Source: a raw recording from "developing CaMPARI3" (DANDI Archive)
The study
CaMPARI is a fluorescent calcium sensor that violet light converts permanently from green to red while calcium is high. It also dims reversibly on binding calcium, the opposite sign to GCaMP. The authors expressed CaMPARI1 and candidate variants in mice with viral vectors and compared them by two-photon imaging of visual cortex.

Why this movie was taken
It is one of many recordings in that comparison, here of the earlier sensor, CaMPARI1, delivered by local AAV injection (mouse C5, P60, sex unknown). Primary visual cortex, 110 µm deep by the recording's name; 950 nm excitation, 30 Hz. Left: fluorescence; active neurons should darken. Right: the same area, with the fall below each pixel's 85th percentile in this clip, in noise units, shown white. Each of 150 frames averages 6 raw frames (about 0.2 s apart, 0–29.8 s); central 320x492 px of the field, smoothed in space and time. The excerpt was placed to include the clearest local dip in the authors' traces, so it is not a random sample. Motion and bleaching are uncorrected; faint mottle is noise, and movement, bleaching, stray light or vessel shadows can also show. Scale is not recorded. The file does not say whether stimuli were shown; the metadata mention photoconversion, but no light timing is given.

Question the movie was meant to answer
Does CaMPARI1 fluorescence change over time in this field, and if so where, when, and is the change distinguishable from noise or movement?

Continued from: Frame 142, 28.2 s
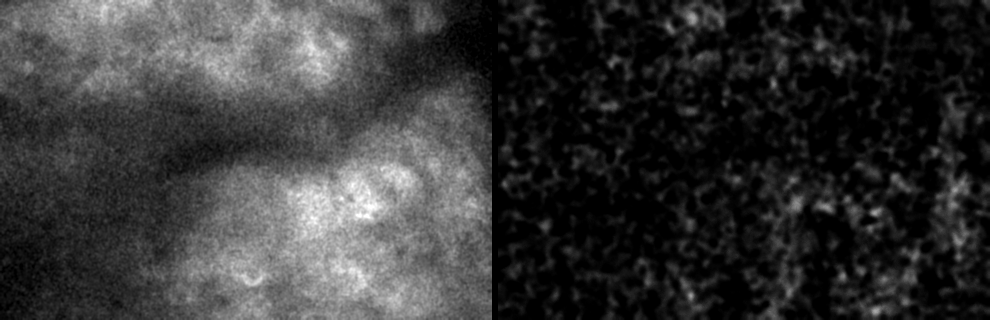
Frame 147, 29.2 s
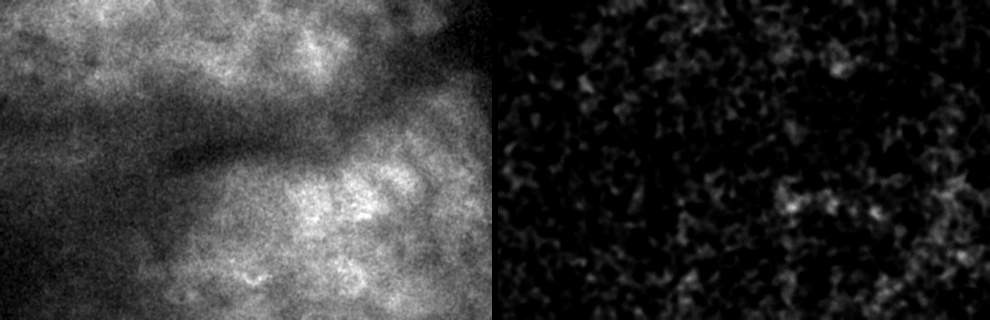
No outlined neuron shows a new calcium response. Three small dim patches lie in a row across the brightest cluster, from its inner flank to the edge of its outer lobe. The first two hold their places, while the outermost tightens from a broken ring into a compact spot by 28.8 s. All three remain at 29.2 s as much of the surrounding mottle thins, so they are probably more than noise. Calcium lingering in several dendrites or in neuropil could keep CaMPARI1 dim there, but the patches neither fill a soma nor clearly recover.

Movement is the better explanation. From 28.2 to 28.8 s the whole field shifts by more than half a pixel, one of the largest displacements so far, and the row sits among steep brightness edges. The outermost spot lies where local dimming accompanied a similar shift near 14 s. The innermost patch also lies under one of the drifting bands.

The trail below the inner patch breaks up by 28.8 s, unlike a continuous dendrite responding along its length. The arc neuron flattens toward a shallow V but keeps its bright cytoplasm, so a focus change fits better than a second burst. Its earlier dip and recovery remain the only convincing response.

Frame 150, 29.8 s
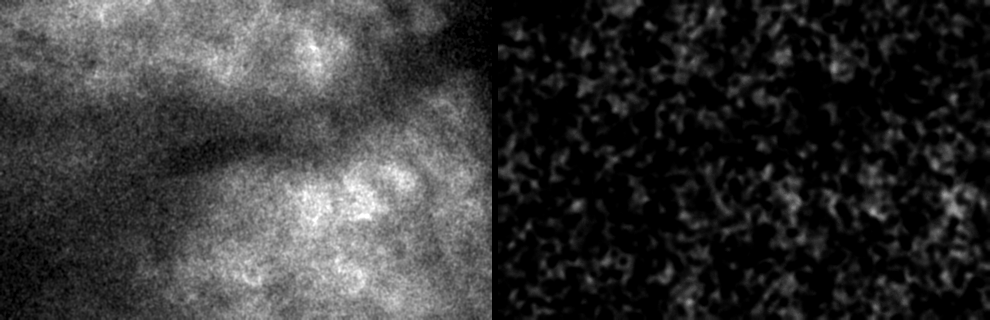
The cortex ends the clip without a second convincing calcium response. The three small dim patches across the brightest cluster weaken by 29.8 s, with the inner ones losing their compact shape and the outermost thinning to a short streak, as the field moves part of the way back. Calcium clearing from dendrites or neuropil could do this, but movement fits the timing at least as well. The rise in mottle in the last frames is mainly noise: the field's overall brightness hardly changes, and temporal smoothing has fewer frames to average at the clip's end.

A patch near the field's side strengthens from 29.4 s. It could be active neuropil, but it has no cell outline, lies within one of the drifting bands and has no time to recover. The arc neuron's outline softens without a matching compact drop, so a slight focus change or noise fits better than spiking.

CaMPARI1 fluorescence therefore does change here, but only the arc neuron's dip, beginning at about 17.6 s, deepest at 18.2–18.8 s and followed by a tail to about 22.4 s, stands clearly above noise and is hard to explain by movement. One event in a chosen excerpt cannot give this field's activity rate.

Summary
Layer 1–2/3 neurons in mouse visual cortex carry CaMPARI1 in their cytoplasm. When spikes admit calcium, the sensor's calmodulin binds calcium and its partner peptide, and the chromophore dims. As pumps and exchangers clear calcium, brightness returns. From 0 to 17.2 s no outlined neuron responds convincingly. One neuron, seen as an arc of cytoplasm around a dark, probably nuclear centre, begins to dim at 17.6 s, loses about 20% of its brightness by 18.2–18.8 s, regains half by about 19.6 s and recovers fully, in place, only near 22.4 s. A burst of spikes is the likeliest cause; the slow return fits calcium clearance and CaMPARI1's slow calcium unbinding [PMC6202339]. Most other dimming has non-neuronal sources: tissue and vessel brighten and dim together by a few percent, straight parallel bands drift slowly across tissue and vessel alike, and the field shifts by up to about half a pixel. A patch across the vessel (22.6–24.0 s) dims and recovers locally, but only marginally above noise.

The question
Yes, for one neuron. Its soma-sized dip at 17.6–19.8 s, with a tail to about 22.4 s, is about twice as deep as the deepest dip at other soma-sized places in the labelled tissue once the field-wide changes and bands are allowed for. It recovers in the same place, the field holds still while it happens, and the small neighbouring cell shows no comparable dip, so sideways movement is very unlikely; a purely local change in depth is not fully excluded. The other changes are not safely distinguishable from artefact or noise. The cluster spot near 14 s and the row of patches at 28.8–29.2 s coincide with shifts of the field, the strips and trails belong to the drifting bands, and the patch across the vessel is near the noise limit. The excerpt was chosen around a dip, so it cannot give an activity rate, and nothing links this response to a stimulus.

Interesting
First, the arc neuron's dark centre dims by about 15% along with its cytoplasm. The fluorescence panel is smoothed too lightly to explain this, so light from cytoplasm above and below the nucleus is the likeliest source; some sensor in the nucleus is possible. Confidence is moderate that the centre dims, low for the cause. Stacks with a nuclear marker would test it.

Second, the arc neuron is about 9% dimmer during the first three seconds than just before its burst. This could be the tail of an earlier response, but the neuron's brightness also varies by several percent as its outline changes, so focus is likelier. Confidence is low. A longer recording with a calcium-insensitive red marker would separate calcium from focus.

Third, a faint structure inside the vessel band darkens over the first three seconds, stays low until about 6 s, recovers partly, and then brightens irregularly until about 16 s to well above its starting level. This is far slower than the arc neuron's response. I am fairly sure it changes, but not of its cause: slow focus drift, a change in vessel diameter or blood flow, or slow calcium in a process beside the vessel. Imaging vessel diameter with a dye in the blood, together with the red marker, could distinguish these.

